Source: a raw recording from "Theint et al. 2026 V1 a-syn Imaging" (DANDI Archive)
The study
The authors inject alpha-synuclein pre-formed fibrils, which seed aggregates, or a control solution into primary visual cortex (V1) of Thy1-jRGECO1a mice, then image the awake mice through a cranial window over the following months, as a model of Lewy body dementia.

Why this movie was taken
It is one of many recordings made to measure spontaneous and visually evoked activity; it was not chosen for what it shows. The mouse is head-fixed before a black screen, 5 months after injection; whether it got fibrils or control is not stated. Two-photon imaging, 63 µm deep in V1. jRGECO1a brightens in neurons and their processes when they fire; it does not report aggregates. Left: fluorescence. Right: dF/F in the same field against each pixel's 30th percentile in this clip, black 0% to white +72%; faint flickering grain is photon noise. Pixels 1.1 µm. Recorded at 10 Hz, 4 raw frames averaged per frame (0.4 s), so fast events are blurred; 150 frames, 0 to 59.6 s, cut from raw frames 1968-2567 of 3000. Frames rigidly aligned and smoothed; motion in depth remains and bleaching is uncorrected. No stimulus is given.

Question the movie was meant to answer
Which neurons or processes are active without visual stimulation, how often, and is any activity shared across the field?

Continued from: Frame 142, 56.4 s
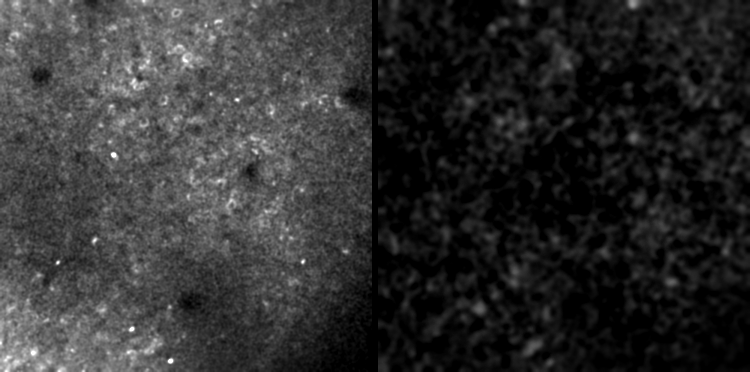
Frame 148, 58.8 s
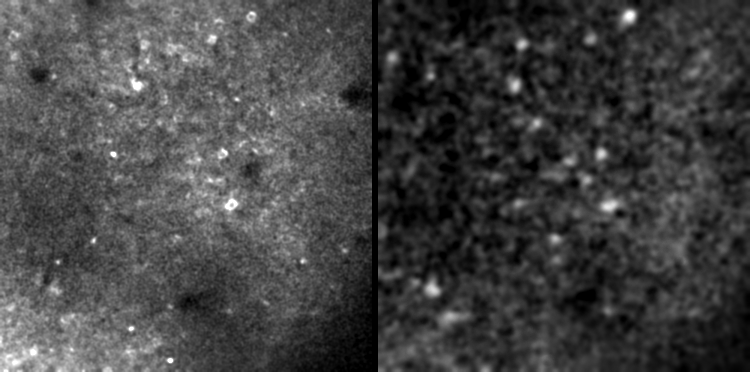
The cortex moves through two brief local groups, then a near-silence and a broad activation. Two neighbouring rings beside the edge vessel, faintly resolved at 56.4 s, brighten together at 56.8 s, stay raised at 57.2 s and are largely quiet by 57.6 s. This fits paired bursts in small cell bodies, perhaps from shared input. A cluster left of the central vessel peaks at 57.2 s; one member was already rising at 56.8 s, which favours calcium entry, and the fast fade is within the indicator's clearance rate.

Near-silence at 58.0 s, with many rings still visible, gives way at 58.4 s to several separate sites, mostly weaker by 58.8 s as others replace them. About twelve sites are then active across the field. A ring at the upper edge becomes the strongest and the ring below the central vessel, resolved earlier in the interval, brightens strongly, so it probably fires. The neuropil rises by about 15% over the same two frames. Focus softens a little from 58.4 s, so motion may change which rings are seen, but the rise is larger than a slip of this size produces elsewhere, so a shared event is the better reading.

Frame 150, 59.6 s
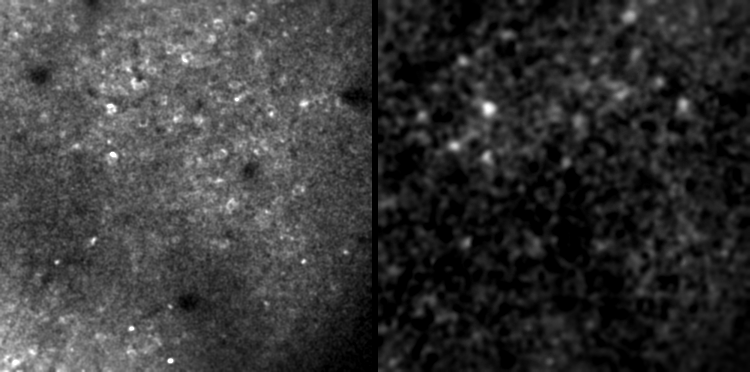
Individual neurons keep firing in turn to the end of the clip. The ring at the upper edge, probably a small cell body, is at the top of the scale at 58.8 and 59.2 s, then falls to a moderate level at 59.6 s while still resolved, as a sustained spike burst and clearance would look. The ring below the central vessel likewise fades over two frames without vanishing. Another upper-field ring flares only at 59.2 s.

At 59.6 s a ring between the upper-left and central vessels dominates, with weaker sites nearby and beside the edge vessel, as the neuropil falls by about 6%. Focus is slightly softer than usual in these last frames, so a small depth change may add to which cells stand out.

Over this minute, neurons fire sparsely and sometimes repeatedly, in changing groups of up to about sixteen of the 142 profiles followed. Those groups gather when the neuropil brightens across the whole field, a swing that does not follow focus or the brightness of trapped specks. The movie therefore supports a weak shared drive on top of mostly individual firing.

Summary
Cortical neurons bring in calcium when they spike or their dendrites are strongly driven, and jRGECO1a reports this as brightening that fades as calcium is cleared. In this awake superficial V1, small cell bodies and probably dendrites fired mostly in turn or in small, changing groups, within a neuropil haze of fine axons and dendrites that rose and fell across the whole field.

Scattered transients filled the first 10 s. Many sites then rose together at 13.2, 28.4, 29.6, 47.2, 54.4 and 58.8 s, each time with a raised neuropil. Several rings rose and fell while still visible, giving the best evidence of spike bursts: at 39.6-40.0, 44.4, 46.4 and 47.2, 54.0-54.8, 54.8-55.6 and 58.8-59.2 s. Near-silences at 12.0, 34.4, 41.6-42.0 and 50.0 s came with rings in focus, so they were probably real lulls. True movement blurred the tissue briefly, near 3.6, 12.4, 16.4, 34.0 and 41.2 s.

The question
The movie shows clearly that individual structures are active without a stimulus. The best are rings resolved before, during and after a transient: above and beyond the central vessel (38.4-40.4 s), below it (45.6-48.4 s), in the upper field (53.6-55.2 s) and near the upper edge (54.4-56.4 s). Many compact sites cannot be assigned to a soma or dendrite.

Most bursts lasted one frame, 0.4 s, and few exceeded 1.2 s. Of 142 profiles chosen from the average image regardless of activity, about nine in ten had at least one event, typically about three in the minute; the most active, such as the ring below the central vessel, had about ten. These counts depend on the detection threshold.

Some activity is shared. The four quarters of the neuropil rise and fall together (correlation 0.82-0.90), whereas the swings do not follow focus or the brightness of trapped specks, so motion or laser changes cannot explain most of them. The number of active sites follows the neuropil (correlation 0.72) and at its peaks, up to 16 of 142, exceeds what independent firing usually gives. The sharing among cells is weak: nine in ten stay quiet even then. In other V1 recordings, neuropil is likewise coherent over at least 200 µm while cells are only weakly correlated (PMC5519560).

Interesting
First, a few sites fire repeatedly while other rings stay visible and quiet. The ring above and beyond the central vessel is active at 7.6, 11.6, 39.6, 44.4 and 54.4 s, and a site between the upper-left and central vessels at 0.0, 6.4, 18.8, 31.6 and 58.4 s. Some neurons may be more excitable or receive stronger ongoing input. I am fairly sure they repeat, but one minute cannot show a stable trait. Tracking the same cells in depth-corrected sessions over days would test it.

Second, the neuropil can rise or fall by about 10% within 0.4 s. The indicator allows this, since its signal halves in 110-180 ms in V1 neurons of anaesthetised Thy1-jRGECO1a mice (PMC6181368). The drive could be common cortical input or arousal; I am fairly sure the swings are activity, but not of their cause. Pupil and running records with a calcium-insensitive second label would test it.

Third, the lower neuropil falls before the rest at 41.2 s as a speck stretches, and the field stays quiet after focus returns at 41.6 s. A movement may have come with a change of state, but this is one case and confidence is low. Behaviour video would show whether such lulls follow movement.

